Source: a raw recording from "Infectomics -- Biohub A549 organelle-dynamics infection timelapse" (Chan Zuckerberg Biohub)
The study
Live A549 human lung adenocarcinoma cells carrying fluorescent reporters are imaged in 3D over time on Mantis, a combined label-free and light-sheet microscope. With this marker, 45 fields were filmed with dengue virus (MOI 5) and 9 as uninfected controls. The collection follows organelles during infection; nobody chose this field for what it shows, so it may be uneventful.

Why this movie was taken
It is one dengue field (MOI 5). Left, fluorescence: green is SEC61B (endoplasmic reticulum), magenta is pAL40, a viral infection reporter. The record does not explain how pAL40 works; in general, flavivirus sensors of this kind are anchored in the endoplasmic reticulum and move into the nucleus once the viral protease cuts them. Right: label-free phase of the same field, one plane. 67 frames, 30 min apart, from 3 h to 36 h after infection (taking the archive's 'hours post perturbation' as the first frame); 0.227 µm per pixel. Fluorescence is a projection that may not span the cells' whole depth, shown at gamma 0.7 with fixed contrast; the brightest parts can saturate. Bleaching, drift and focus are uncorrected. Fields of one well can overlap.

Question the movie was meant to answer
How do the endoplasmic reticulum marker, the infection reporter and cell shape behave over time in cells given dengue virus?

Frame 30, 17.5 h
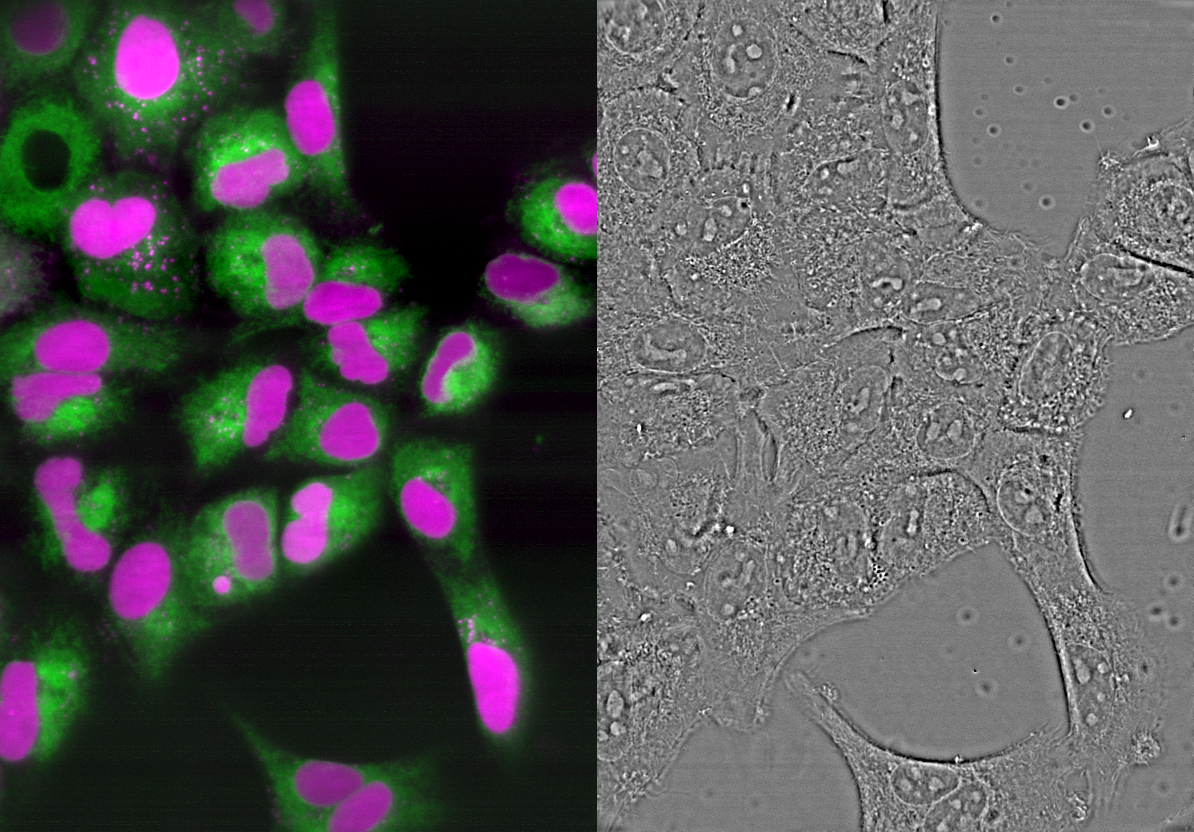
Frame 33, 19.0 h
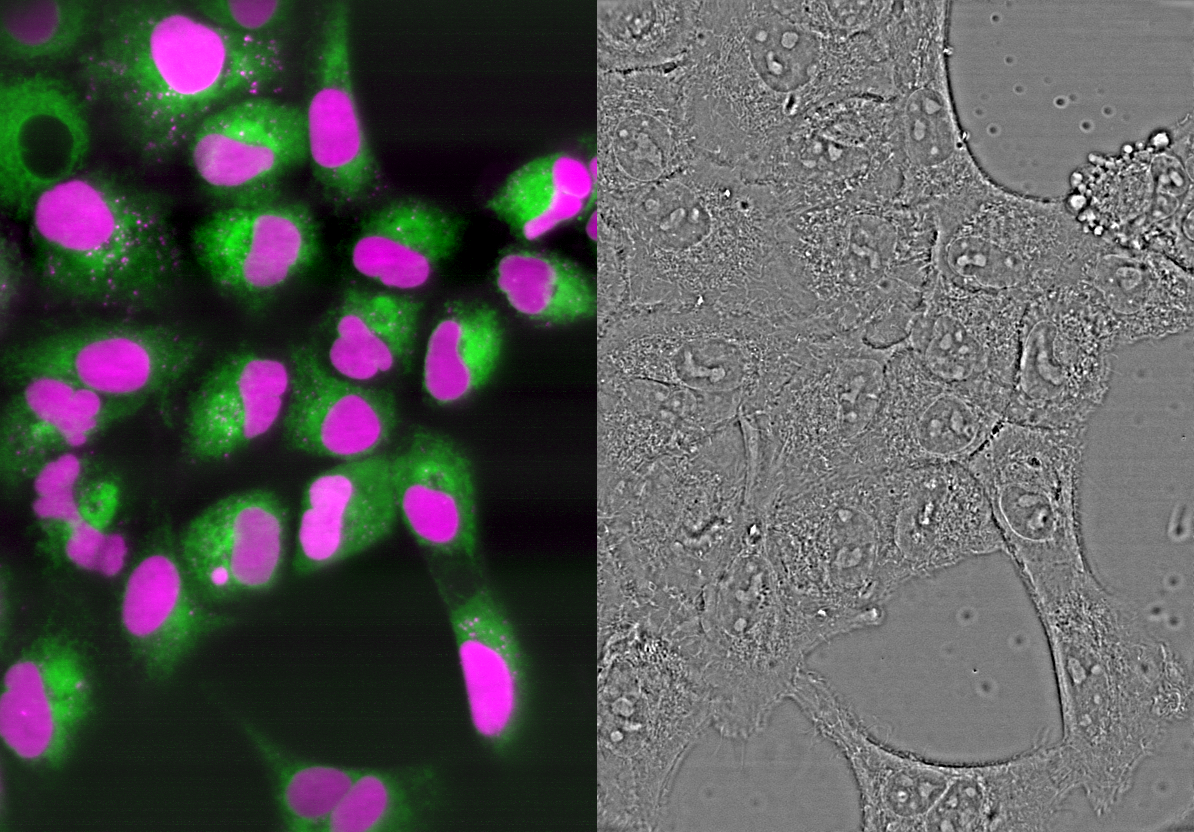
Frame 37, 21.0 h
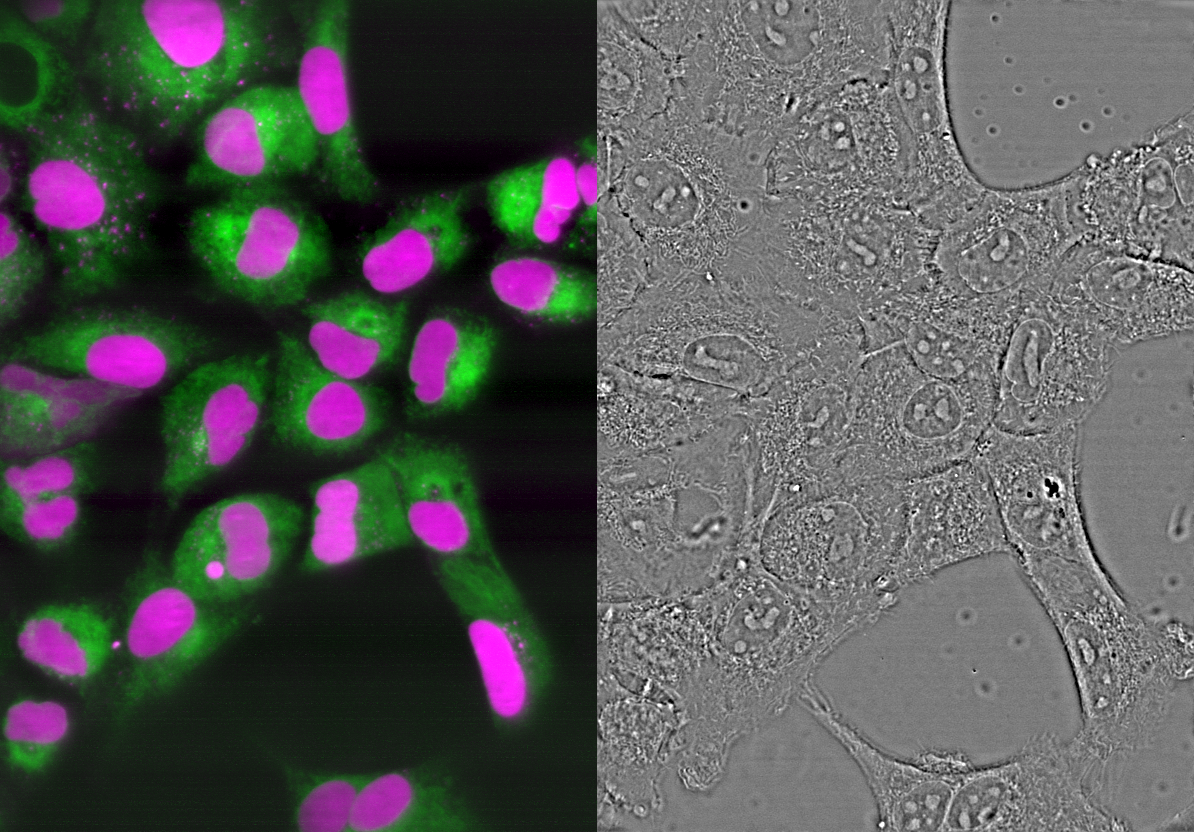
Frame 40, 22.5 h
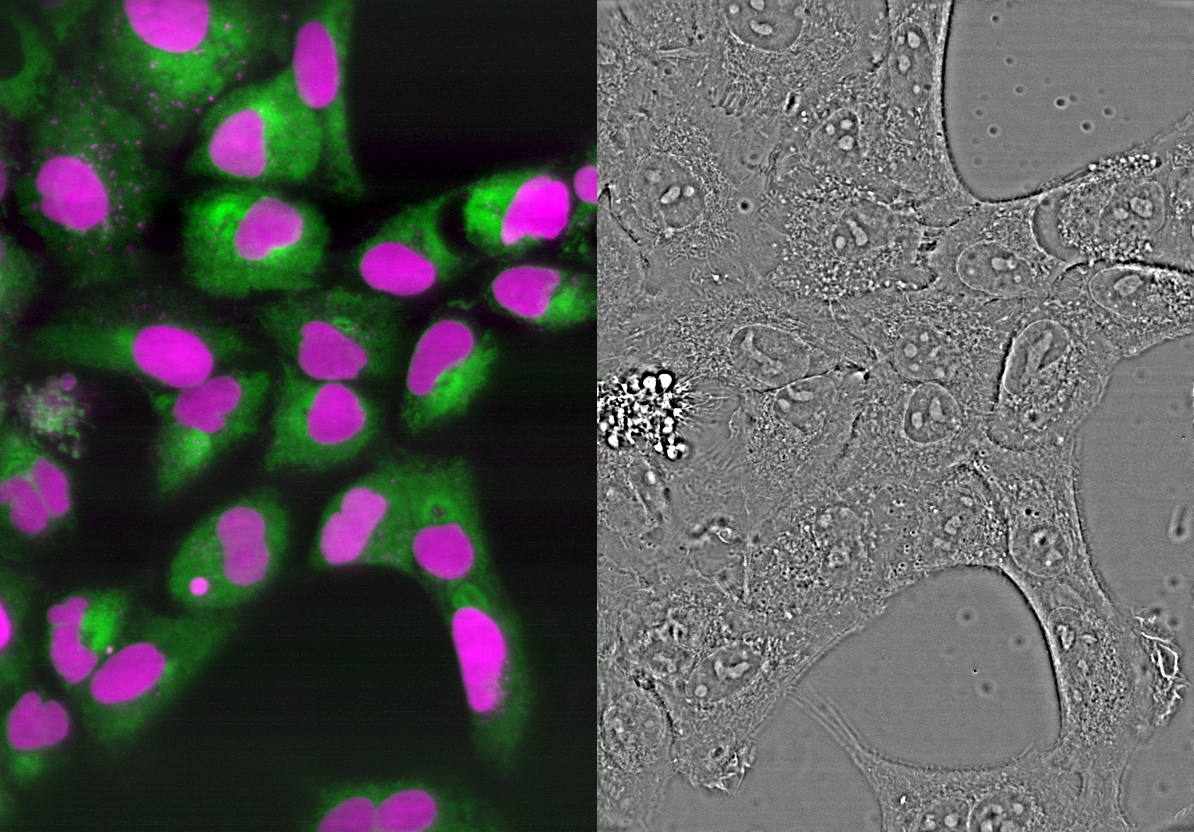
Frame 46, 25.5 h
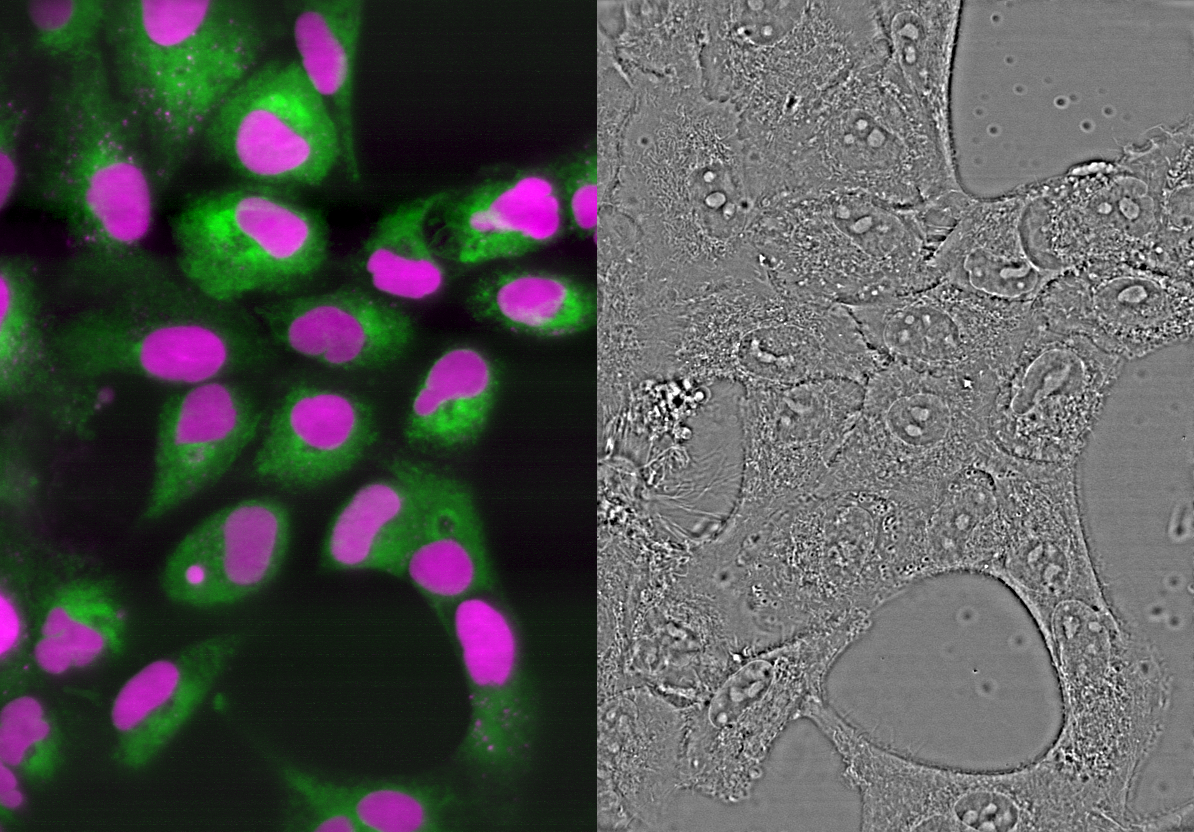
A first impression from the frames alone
A nucleus spills and recaptures its pAL40 half an hour before the cell collapses. Seen: pAL40 fills the cytoplasm of a flat, spread cell at 21 h, is mostly back in the branched nucleus at 21.5 h with a small detached pAL40 body beside it, and the cell is a bleb cluster by 22 h with no daughters. Inference: a strained envelope ruptured and resealed, so released pAL40 acts here as a sensor of nuclear integrity. Known from other cells: interphase nuclei can rupture and be repaired. A rupture linked to virus-associated nuclear deformation would expose chromatin to cytosolic sensors and could contribute to death. This is one event sampled every 30 min.

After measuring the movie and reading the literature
A leaky nucleus reseals shortly before cell death
In one dengue-treated lung cancer cell with a misshapen nucleus, the infection reporter spilled out of the nucleus and was partly pulled back within half an hour, before the cell died; this looks like ordinary rupture and repair of a nucleus, and nothing here shows that the virus caused it or that it killed the cell.

What cannot be tested here comes first. There is no envelope or rupture marker, no full-depth stack, sampling is every 30 min, and uninfected cells keep pAL40 out of their nuclei. Rupture is therefore inferred, and a viral cause or a role in death is untested.

What is seen, in one cell. It is born at about 15.5 h and its lobed nucleus has small buds by 19.5-20.5 h. At 21 h nuclear pAL40 has halved (0.50 to 0.24, gamma-corrected) and a distant cytoplasm patch has tripled (0.031 to 0.100). At 21.5 h the nucleus is back to 0.36 and the rest of the cell has dimmed from 0.091 to 0.060. At 22 h it is a bleb cluster. Neighbouring nuclei do not halve. Against this, recapture is partial, a patch nearer the nucleus did not rise, the far patch had not fallen at 21.5 h, and total signal dropped about 29% as the nucleus crossed the field edge. The projection may miss depth and could explain lost signal, but not the filling of the cytoplasm.

Best reading. Mitosis spills this reporter too, but the target is about 5.5 h old, stays flat, keeps a lobed SEC61B outline and yields no daughters. Rupture and resealing of an interphase nucleus fits best, about 70%. Leakage within a death programme is the main rival.

Repeats. Tracking in five dengue movies gave three hits in 5565 triplets: the target, one mitosis and one lobed nucleus in well B2. The B2 nucleus went 0.37, 0.24, 0.36, but its ring rise was small and debris lay close by. By eye it is still present 19 h later.

Death. In 4 of 4 other deaths inspected in the main movie, the frame before blebbing shows an intact nucleus without a visible leak (my first draft wrongly said three). In A4 a leak without recovery did precede cell loss. One target that died cannot show that rupture contributes.

Literature. Transient ruptures with blebs, mostly repaired within 30 min, are described in human cancer cells, and HIV Vpr and parvovirus cases are known. Deformed Huh7 nuclei leak and re-import GFP-NLS similarly. The record is silent, and the searches listed no dengue rupture report. What remains new is a single instance of a known behaviour, and a caution: this reporter's nuclear signal depends on an intact nucleus as well as on viral protease.

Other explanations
1. Leak as an early step of a death programme, about 17%. For: blebbing within 60 min; an A4 cell leaked without recovery and faded (frames 65-67). Against: the target re-concentrates its reporter at frame 38, and 4 of 4 other deaths inspected showed no leak frame. Rupture inside an already started death programme is not excluded.

2. Aborted mitosis, about 5%. For: mitosis spills the same reporter (frame 25 mother; lower-left cell, frames 35-36), and that cell was still flat at frame 35. Against: about 5.5 h after birth, lobed outline retained, no chromosome mass seen in phase, no daughters.

3. Regulated export or nuclear-pore damage, about 4%. Dengue protease is reported to cleave nucleoporins (PMC7354628, abstract only). Against: the loss is fast and partly reversed in one frame. Not excluded.

4. Overlapping neighbour, about 2%. Against: this nucleus loses signal as its own outline fills.

5. Projection, focus or illumination, about 2%. The projection may not span the cell's depth, so a nucleus moving or thinning in depth could dim and part of the total could be lost. That would not by itself fill the cytoplasm. Neighbours show no matching drop. No frame averaging is described in the record; the a check values are spatial medians.

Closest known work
Nearest opened: PMC7529418 (keyword passages), a review of nuclear membrane ruptures. It describes an NLS-reporter study (its reference 5, Vargas 2012) with ruptures in about 8% of cells, most repaired within 30 min and most with a bleb; also ruptures with HIV Vpr overexpression and in parvovirus-infected fibroblasts, and very rare death in rupturing lamin-deficient fibroblasts. Same: transient spill and return of a nuclear reporter. Differs: no dengue in the passages read. Left as new: one instance in a dengue-exposed A549 cell read by a protease reporter.

PMC8725468 (opened at passages): TGF-beta-deformed Huh7 nuclei rupture and re-import GFP-NLS. Differs: trigger, no virus.

PMC9640912 (opened at passages): dengue reporter with an NLS fluorophore released from the ER; the passages returned do not report rupture.

PMC13761373 (abstract only): blebs typically form within 12 h after mitosis and lead to ruptures.

PMC7354628 (abstract only): DENV/ZIKV protease cleaves nucleoporins.

PMC3342953 (Vargas 2012): attempted, not available.

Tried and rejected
A simple detector of transient diffuse red gave hundreds of hits from cell movement and was dropped. Nucleus tracking over frames 20-67 replaced it and gave 3 hits in 5565 triplets, 1 of them a mitosis. Its thresholds were set knowing the target, nuclei fragment in segmentation, and leaks shorter than the interval or in dim nuclei are missed, so no rate is claimed; finding the target is a positive control, not independent proof. It also did not flag the A4 leak, which had no recovery. Contact sheets of all five dengue movies from frame 23 were inspected. Lobed nuclei are not confined to dengue: a notched nucleus is seen in the uninfected movie, but shape frequencies were not measured.

